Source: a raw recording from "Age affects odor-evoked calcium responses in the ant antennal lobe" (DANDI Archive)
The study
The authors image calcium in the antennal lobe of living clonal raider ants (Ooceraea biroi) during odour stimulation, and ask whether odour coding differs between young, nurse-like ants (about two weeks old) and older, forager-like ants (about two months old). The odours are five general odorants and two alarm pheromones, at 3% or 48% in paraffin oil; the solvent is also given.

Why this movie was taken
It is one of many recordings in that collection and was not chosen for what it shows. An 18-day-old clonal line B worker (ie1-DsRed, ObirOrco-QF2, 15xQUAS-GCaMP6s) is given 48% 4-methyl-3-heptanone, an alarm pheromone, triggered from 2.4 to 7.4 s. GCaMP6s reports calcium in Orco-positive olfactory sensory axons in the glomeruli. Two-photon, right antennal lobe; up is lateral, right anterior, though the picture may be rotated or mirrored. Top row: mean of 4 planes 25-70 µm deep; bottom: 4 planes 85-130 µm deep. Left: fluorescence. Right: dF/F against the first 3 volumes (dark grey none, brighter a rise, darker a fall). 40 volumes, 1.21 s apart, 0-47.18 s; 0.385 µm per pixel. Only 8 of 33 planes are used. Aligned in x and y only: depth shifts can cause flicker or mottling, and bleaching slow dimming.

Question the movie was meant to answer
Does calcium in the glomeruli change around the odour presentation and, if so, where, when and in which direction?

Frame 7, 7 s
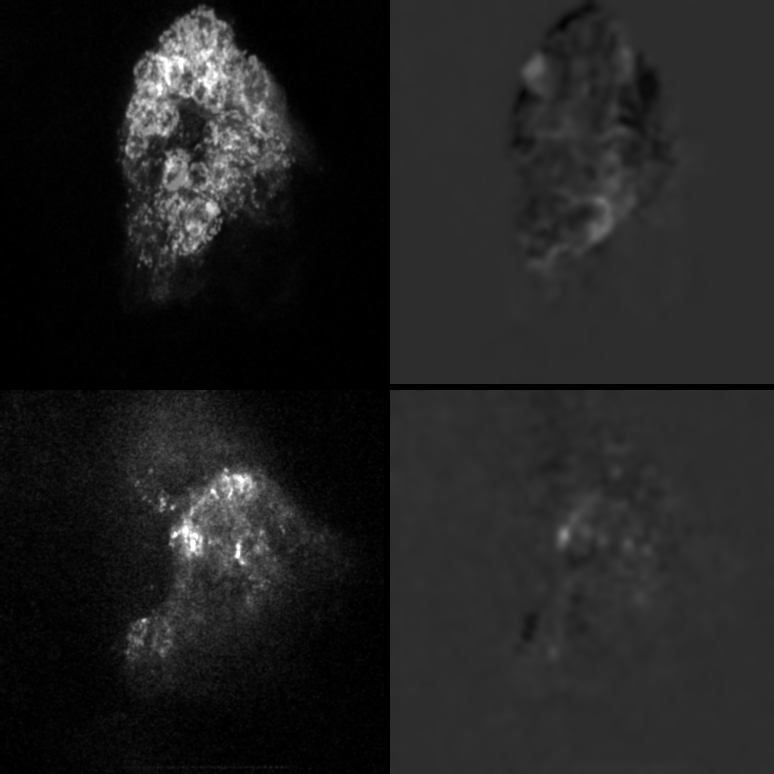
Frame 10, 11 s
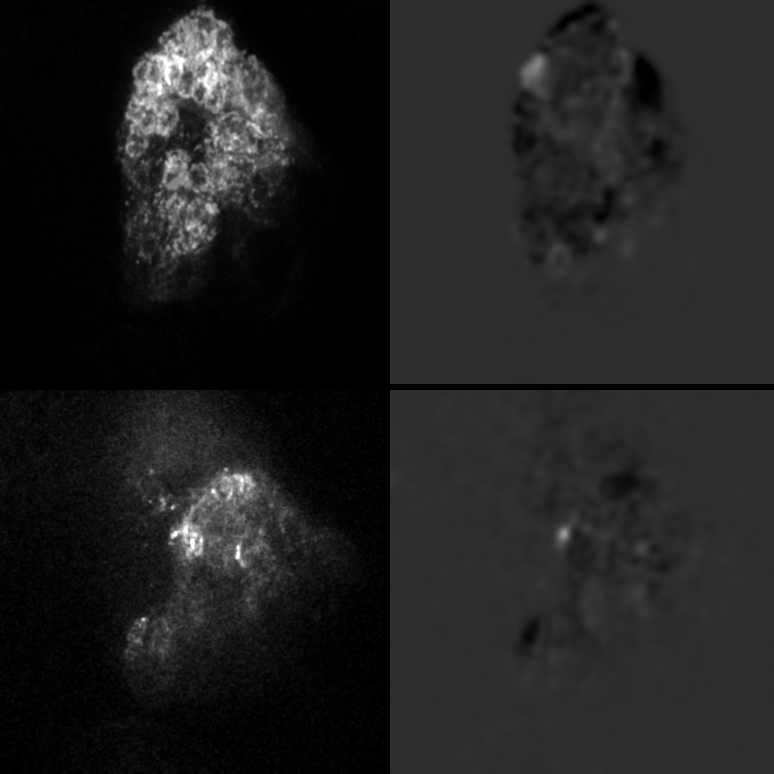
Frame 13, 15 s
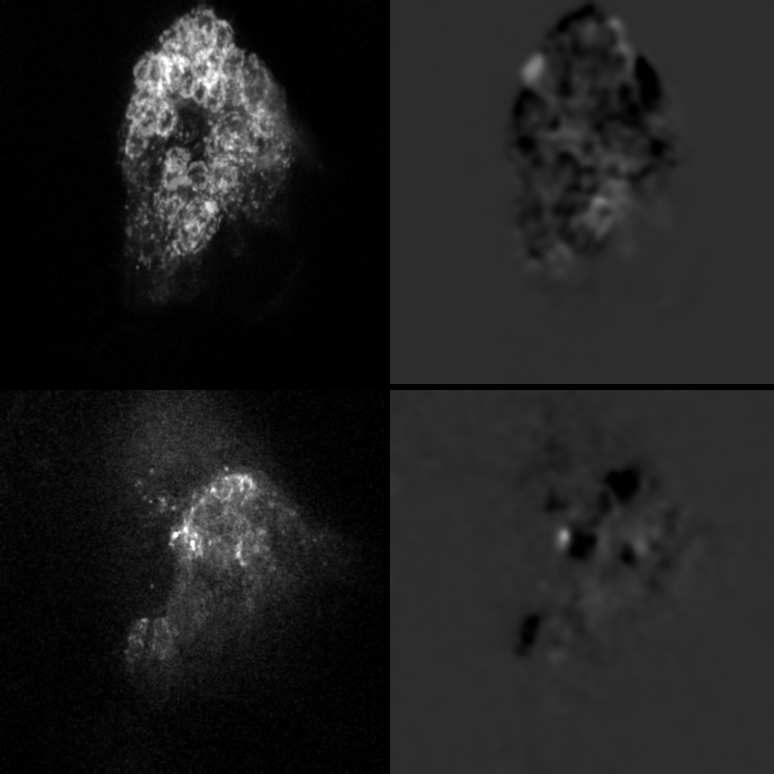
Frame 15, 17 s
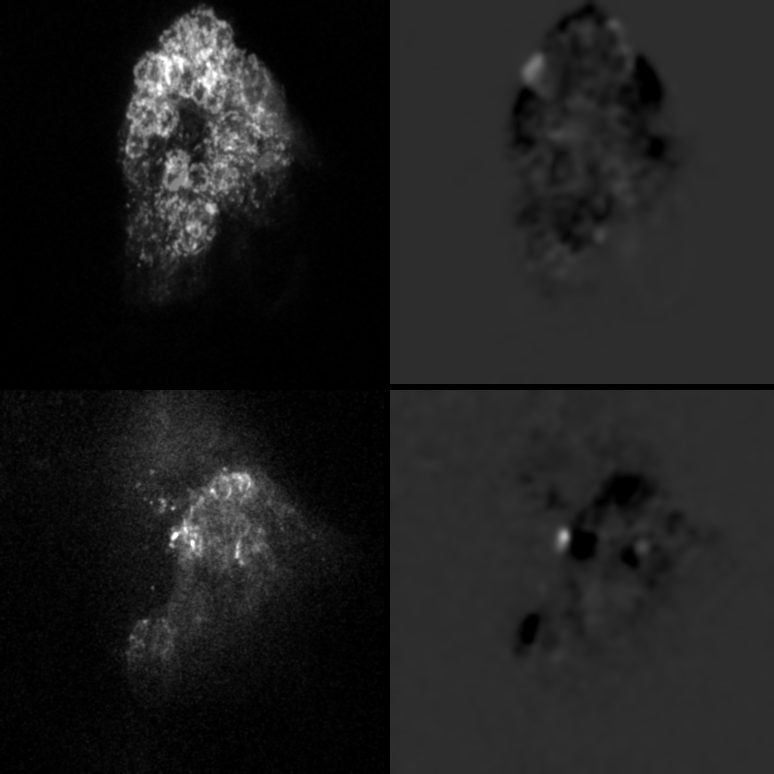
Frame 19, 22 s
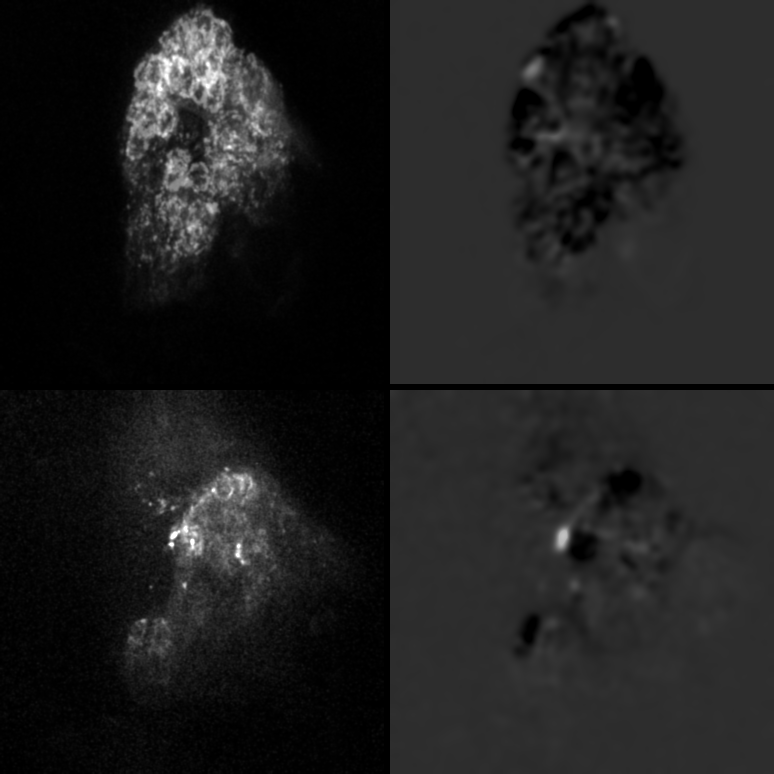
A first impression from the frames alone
One glomerulus responds to the alarm pheromone and far outlasts the trigger. Seen: a compact, glomerulus-sized rise appears at about 6 s, keeps growing after the trigger ends at 7.4 s, stays near its peak to about 16 s and fades to near baseline by about 40-47 s. Known: GCaMP6s decay typically takes a second or two, too short to explain this alone. Inference: lingering vapour, slow unbinding or clearance of the ketone at the receptor, prolonged spiking, or slow presynaptic calcium clearance may keep an alarm signal available for tens of seconds. My earlier comparison found a similar rise and fade in a repeat with this odour but none with ethanol, which favours a real response. A depth shift still shapes the trace, as the dip at 28 s shows.

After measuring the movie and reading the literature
Ant smell cluster stays active after alarm odour
In two of two alarm-odour trials of one young ant, and not in its one ethanol trial, a small cluster of smell-nerve endings brightened and stayed bright for about 20 seconds after the 5-second odour trigger ended; why it lasts is untested, and lingering odour could be the cause.

What could not be tested comes first. Only eight of 33 planes were available, averaged in fours without depth correction; no solvent, 3% dose, vapour trace or spikes were available. The cause of the slow fade is therefore untested.

What is seen is one superficial glomerulus, about 10 um wide, that brightens during the 4-methyl-3-heptanone trigger. It starts by 4.8 s, peaks near +45% at about 11 s and stays near that to 16 s, while surrounding tissue is flat over 7-13 s. It does so in 2 of 2 alarm-odour trials of this ant, more weakly in the second, and in 0 of 1 ethanol trials. 

Plane averaging and depth drift could make a bright edge, and they do shape this trace. The outer half stays bright to the end and the internal pattern degrades. So I compared the inner half across the three same-ant movies. Over 19-29 s it is +0.19 and +0.10 with the alarm odour against 0.00 with ethanol. Over 30-40 s it is +0.03, +0.03 and +0.04, so nothing is left that ethanol does not also show. The supported claim is a response lasting about 20 s beyond the trigger; the fade to 40-47 s described by the first reader may be partly edge movement. The 28 s dip is at least partly motion.

'One glomerulus' is too narrow. A second superficial site responds in both alarm-odour trials and halves sooner, at 15.7 and 23.0 s. In 2 of 2 other ants given this odour, unmatched glomeruli halve at 24-29 s. Over the four alarm-odour movies, 8 of 12 detected sites halve at or after 24 s and 4 of 12 earlier. Slow rises are not exclusive to the alarm odour: one deep site in the ethanol movie and one deep cluster in an old ant given ethylpyrazine also rise slowly, either of which may be drift or spontaneous activity.

My preferred account, at about 60%, is odour outlasting the valve trigger plus slow axonal calcium and indicator. The faster sites count against it unless glomeruli differ in sensitivity. Receptor-specific slow termination, known in flies, stays possible. Sensory-axon calcium outlasting odour is also known in flies.

The nearest paper is the source, PMC11265976. It reports the sparse response, takes peak at frames 9-14 and area to frame 40, and its captions describe time courses. Its figures were not visible. What may be new is only the edge-controlled duration and the difference between two sites in one ant. The first reader's observation stands with a shortened tail; keeping an alarm signal available is an untested reading.

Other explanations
1) Depth shift alone makes the bright patch: about 4%. Against: repeats in the same place, absent with ethanol despite a ring fall of about 0.22. For: the raw movie averages 4 planes 15 um apart without depth correction, and the ethanol movie contains an unrelated slow bright site. 
2) Most of the tail between 19 and 29 s is drift or edge: about 15%. Against: inner half 0.189 and 0.104 vs -0.003. After 30 s drift or edge cannot be excluded, and the inner half gives no evidence of response. 
3) Receptor-specific slow termination or prolonged firing as a main cause: about 20-25%. For: faster second site in the same trials, and precedent in flies. Against: several unmatched glomeruli are slow. 
4) Slow presynaptic calcium or indicator buffering as a main cause: about 25%. Against: faster sites with the same indicator. 
5) Lingering vapour or odour in antennal lymph as a main cause: about 35-40%. Against: differing decay between sites, though high-sensitivity receptors would hold on longer. 
Numbers for 3-5 are judgements, overlap, and are conditional on a real tail.

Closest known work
Nearest: PMC11265976 (opened, by passages): the same data and the same sparse glomerular response; captions describe time series. Left as new: only a measured duration for one glomerulus (about 20 s past the trigger, edge-controlled) and the finding that a second site in the same trials halves earlier; both may be in its unseen figures. 
PMC5960692 (opened, by passages): Drosophila sensory-axon calcium responses classed on, off or prolonged after PID-checked 10 s odours; same phenomenon; differs in insect and odour, and most positive responses fell rapidly after offset within a 20 s recording. 
PMC4735300 (opened, by passages): Drosophila Or42b neurons fire for minutes after a 0.5 s pulse of particular odorants, receptor-specific; a known mechanism, by spikes, not in ants. 
PMC11449909 (search abstract only): moth pheromone neurons encode stimulus duration. 
The authors' earlier study (their reference 18) was not found in searches and an id tried from memory was not in the collection, so prior publication of these kinetics cannot be excluded.

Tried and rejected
Dividing by the ring: rejected, since in ethanol the ratio creeps to about +0.3 with no odour response. Principal-component regression: PC1 is uncorrelated with the core trace, but PC2 is at -0.69, so slow calcium and slow drift cannot be separated this way, a result that goes against a clean reading. Fits with a free offset were unstable. Deep spot in ant 1 (+0.8 smoothed, peak 23 s, 7.5% saturated) not used as support: a similar landmark rises with ethanol too, peak 0.30. In ethanol and the repeat that landmark halves by about 15 s, but its trace keeps falling to about -0.4, so it is not a clean fast-decay control. My first report called the tail simply generic; faster sites found in a check weaken that.

